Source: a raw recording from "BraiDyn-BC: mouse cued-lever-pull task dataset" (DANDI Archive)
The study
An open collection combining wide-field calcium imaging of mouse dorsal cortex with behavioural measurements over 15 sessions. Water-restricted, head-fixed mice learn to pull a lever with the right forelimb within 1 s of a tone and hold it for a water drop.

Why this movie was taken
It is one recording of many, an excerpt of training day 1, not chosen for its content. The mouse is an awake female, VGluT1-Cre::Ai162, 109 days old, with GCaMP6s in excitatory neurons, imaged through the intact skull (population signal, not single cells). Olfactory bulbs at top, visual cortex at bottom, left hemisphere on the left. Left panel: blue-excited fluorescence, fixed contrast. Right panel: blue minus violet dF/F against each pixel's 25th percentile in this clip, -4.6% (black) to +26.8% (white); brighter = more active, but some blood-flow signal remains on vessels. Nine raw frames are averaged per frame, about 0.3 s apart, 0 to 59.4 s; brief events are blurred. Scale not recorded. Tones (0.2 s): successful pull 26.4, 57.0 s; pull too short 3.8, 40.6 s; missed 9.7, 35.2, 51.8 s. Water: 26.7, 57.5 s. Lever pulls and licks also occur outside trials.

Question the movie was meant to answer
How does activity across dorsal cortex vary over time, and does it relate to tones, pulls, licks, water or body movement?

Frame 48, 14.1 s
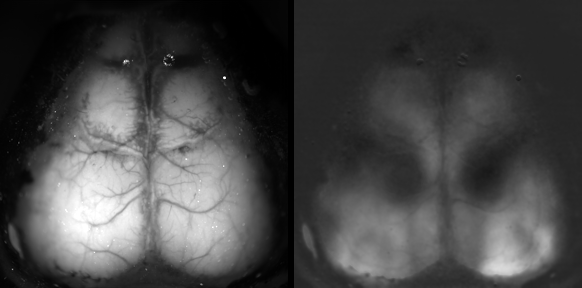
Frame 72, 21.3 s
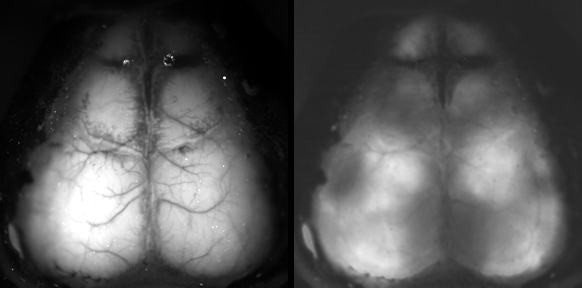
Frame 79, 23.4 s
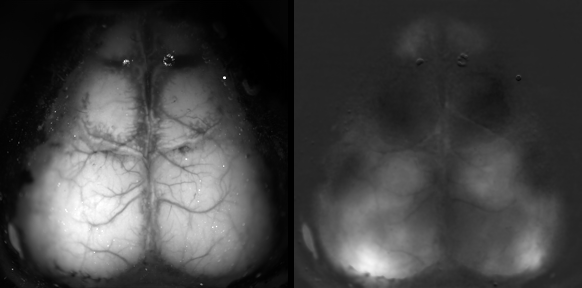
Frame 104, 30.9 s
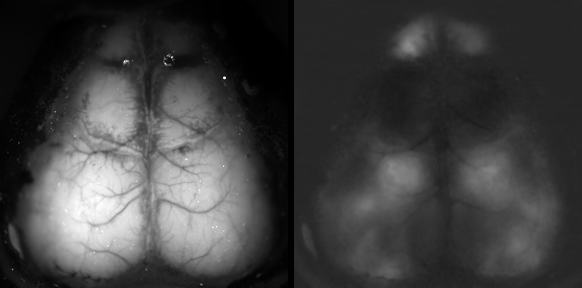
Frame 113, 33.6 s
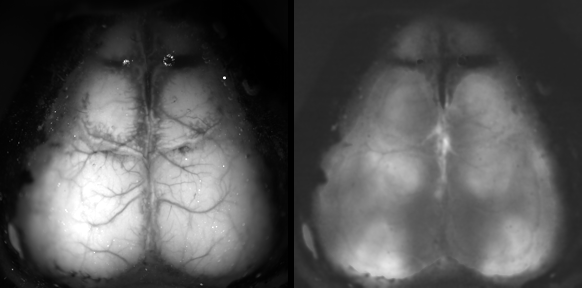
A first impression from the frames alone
Somatosensory patches are locally excluded from otherwise near-global bursts. The frames show sharply bounded low zones on both sides at 14.1, 46.5, 54.6 and 55.8-56.4 s while surrounding excitatory populations are active. The same zones become active around licks or pulls (47.4 s). So the bursts are not uniform brightening. Local inhibition or withdrawn thalamic drive during stillness is an inference. The exclusion is not absolute, because the patches take part more at 6.0 s and in the movement-linked state at 21.3 s.

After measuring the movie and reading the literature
Body-touch cortex often sits out spontaneous bursts
In this mouse, in 7 of 11 brief cortical bursts with no lick or lever pull nearby, two matching patches that probably map the limbs and trunk rose less than half as much as the cortex around them, although the same patches usually rose more than their surroundings (6 of 8 bursts) when it licked or pulled.

What cannot be tested comes first. There was no body video, so stillness during the bursts is unproven. Spikes, inhibition and thalamus were not recorded, so the mechanism is unknown. And the same mouse's resting movie went against a general rule: the patches rose less than half as much as their surroundings in only 3 of 21 bursts, and their recruitment did not follow the load cell (rho -0.04).

What is seen is solid for this movie. At 14.1, 46.5, 54.6 and 56.4 s two mirror-image mid-cortical patches stayed within -0.6 to 1.7% while visual cortex reached 11-27%; at 56.1 s they fell to about -2% beneath frontal activity of 12-14%. The reader's exceptions at 6.0 and 21.3 s are real. 'Near-global' is too strong, because lateral cortex or one visual area is also low in some frames.

Bursts detected without the patches gave 11 away from licks and pulls. The patches rose less than the surrounding annulus in 11 and less than half as much in 7 (median 1.7% against 5.6%). At licks or pulls they rose less in only 2 of 8. Placing the patch from the other half of the movie changed none of these counts. A position control narrows the claim: 21% of positions match '11 of 11', but only 4% match the depth. Uncorrected blue fluorescence shows a shallower hole, so the subtraction deepens it without creating it. Averaging acts equally on all regions; the excerpt limits numbers.

Strong sparing recurred in the same mouse on day 15 (3 of 3). Two other mice showed attenuation (6 of 6 and 4 of 4 below annulus) but rarely strong sparing (2 of 6, 1 of 4); one was untestable.

The simplest reading is ordinary regional tuning: limb and trunk somatosensory cortex, identified only by position and movement activity, is driven mainly by movement, while visual and frontal areas also fluctuate without it. Patch activity follows load in task movies (rho 0.68-0.81), though the annulus nearly does too. Burst type is a serious rival, because resting bursts had a larger frontal part (13.2% against 5.5%). Pre-movement suppression is confounded with time since the last event.

The source passages read describe pull-related activity, not sparing. Nearest is Shahsavarani et al. (PMC10592480): paw cortex active in locomotion, frontal, lateral somatosensory and visual fluctuations at rest. Only the burst-by-burst counts, and the possible task-rest difference in one mouse, remain. Body and face video across sessions would settle the latter.

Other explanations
1. Different kinds of burst. Rest bursts had larger frontal rises (13.2% v 5.5%; V1 13.9 v 12.8%), so recruitment may depend on burst type rather than on movement. About 35% as a contributor; overlaps with the best explanation. Not separable in one movie per state.
2. Active local inhibition or down-state (about 10%). For: dips below baseline (-2.4% at 56.1 s). Unresolved: lost excitation or indicator decay gives the same; only excitatory cells imaged.
3. Pre-movement suppression (about 15% as a contributor). For: in main, strongest contrasts at 1.8, 7.5, 14.1, 39.6, 46.5, 56.4 s fall 0.2-1.3 s before the next lick/pull. Against: confounded with time since the last (rho -0.84 since, 0.61 until) and inconsistent elsewhere (until: 0.25, -0.17, 0.47, 0.14).
4. Calcium decay hiding a rise (under 10%). Against: still spared 3.5-5.3 s after the last event (54.6, 56.4, 14.1 s); restricting to over 2.5 s after gives 11 of 11 below, 7 of 11 under half.
5. Blood-flow correction, baseline or brain motion (under 5% as the whole cause): in uncorrected blue and in trough-to-peak rises. Correction does deepen the hole.
6. Unrecorded face, eye or twitch movements driving the bursts. Open: image steps correlate with bursts in 6 of 6 movies (rho 0.24-0.60); it would remove 'still', not the sparing.
7. Uniform brightening or light leak: excluded by regional maps.

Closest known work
Nearest, opened: PMC10592480 (Shahsavarani 2023; text passages). Same: wide-field neuronal imaging in awake mice; forepaw and hindpaw sensory regions strongly active in locomotion; strong fluctuations in quiet rest, 'most strongly in the anterior lateral frontal, lateral somatosensory and visual cortices'. Differs: wheel, jRGECO1a, correlation and variance in 10 s windows. Left as new: the burst-by-burst counts of patch sparing in a lever task, and its near-absence in one resting movie.

PMC9876570 (awake ripples; opened). Same: regionally patterned events in motionless awake mice. Differs: voltage/glutamate; strongest hyperpolarisation in retrosplenial, not limb cortex.

PMC12307678 (source; opened): pull-related somatosensory activity, not sparing.

PMC10120783, PMC12871110 (search results only, not opened): cortex-wide dynamics around locomotion or forepaw movement.

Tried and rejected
- '11 of 11 below the annulus' as the headline: 21% of positions do as well; in the day-15 and GC#66 movies 45% and 22% do. Depth there is matched by 10% and 6% of positions, so those repeats are weaker than main.
- Time since last v until next movement: confounded.
- Load as a per-burst stillness measure: too coarse.
- GC#130 and GC#116: automatic patch too lateral; rerun with main's position. GC#130 then attenuates (4 of 4) but is rarely spared (1 of 4); GC#116 still has no quiet bursts.
- 46.5 s lies 0.2 s before a pull: busy in checks (11 quiet), quiet in a check (12).
- Averaging and excerpting: nine-frame averaging can blur and shrink brief peaks but applies to all regions alike, so cannot by itself make a local hole (inference; raw frames not available). The per-clip 25th-percentile baseline is avoided by trough-to-peak rises, apart from scale. Blue minus violet deepens the hole but blue alone shows it. A 60 s excerpt gives few bursts, and may be unrepresentative.

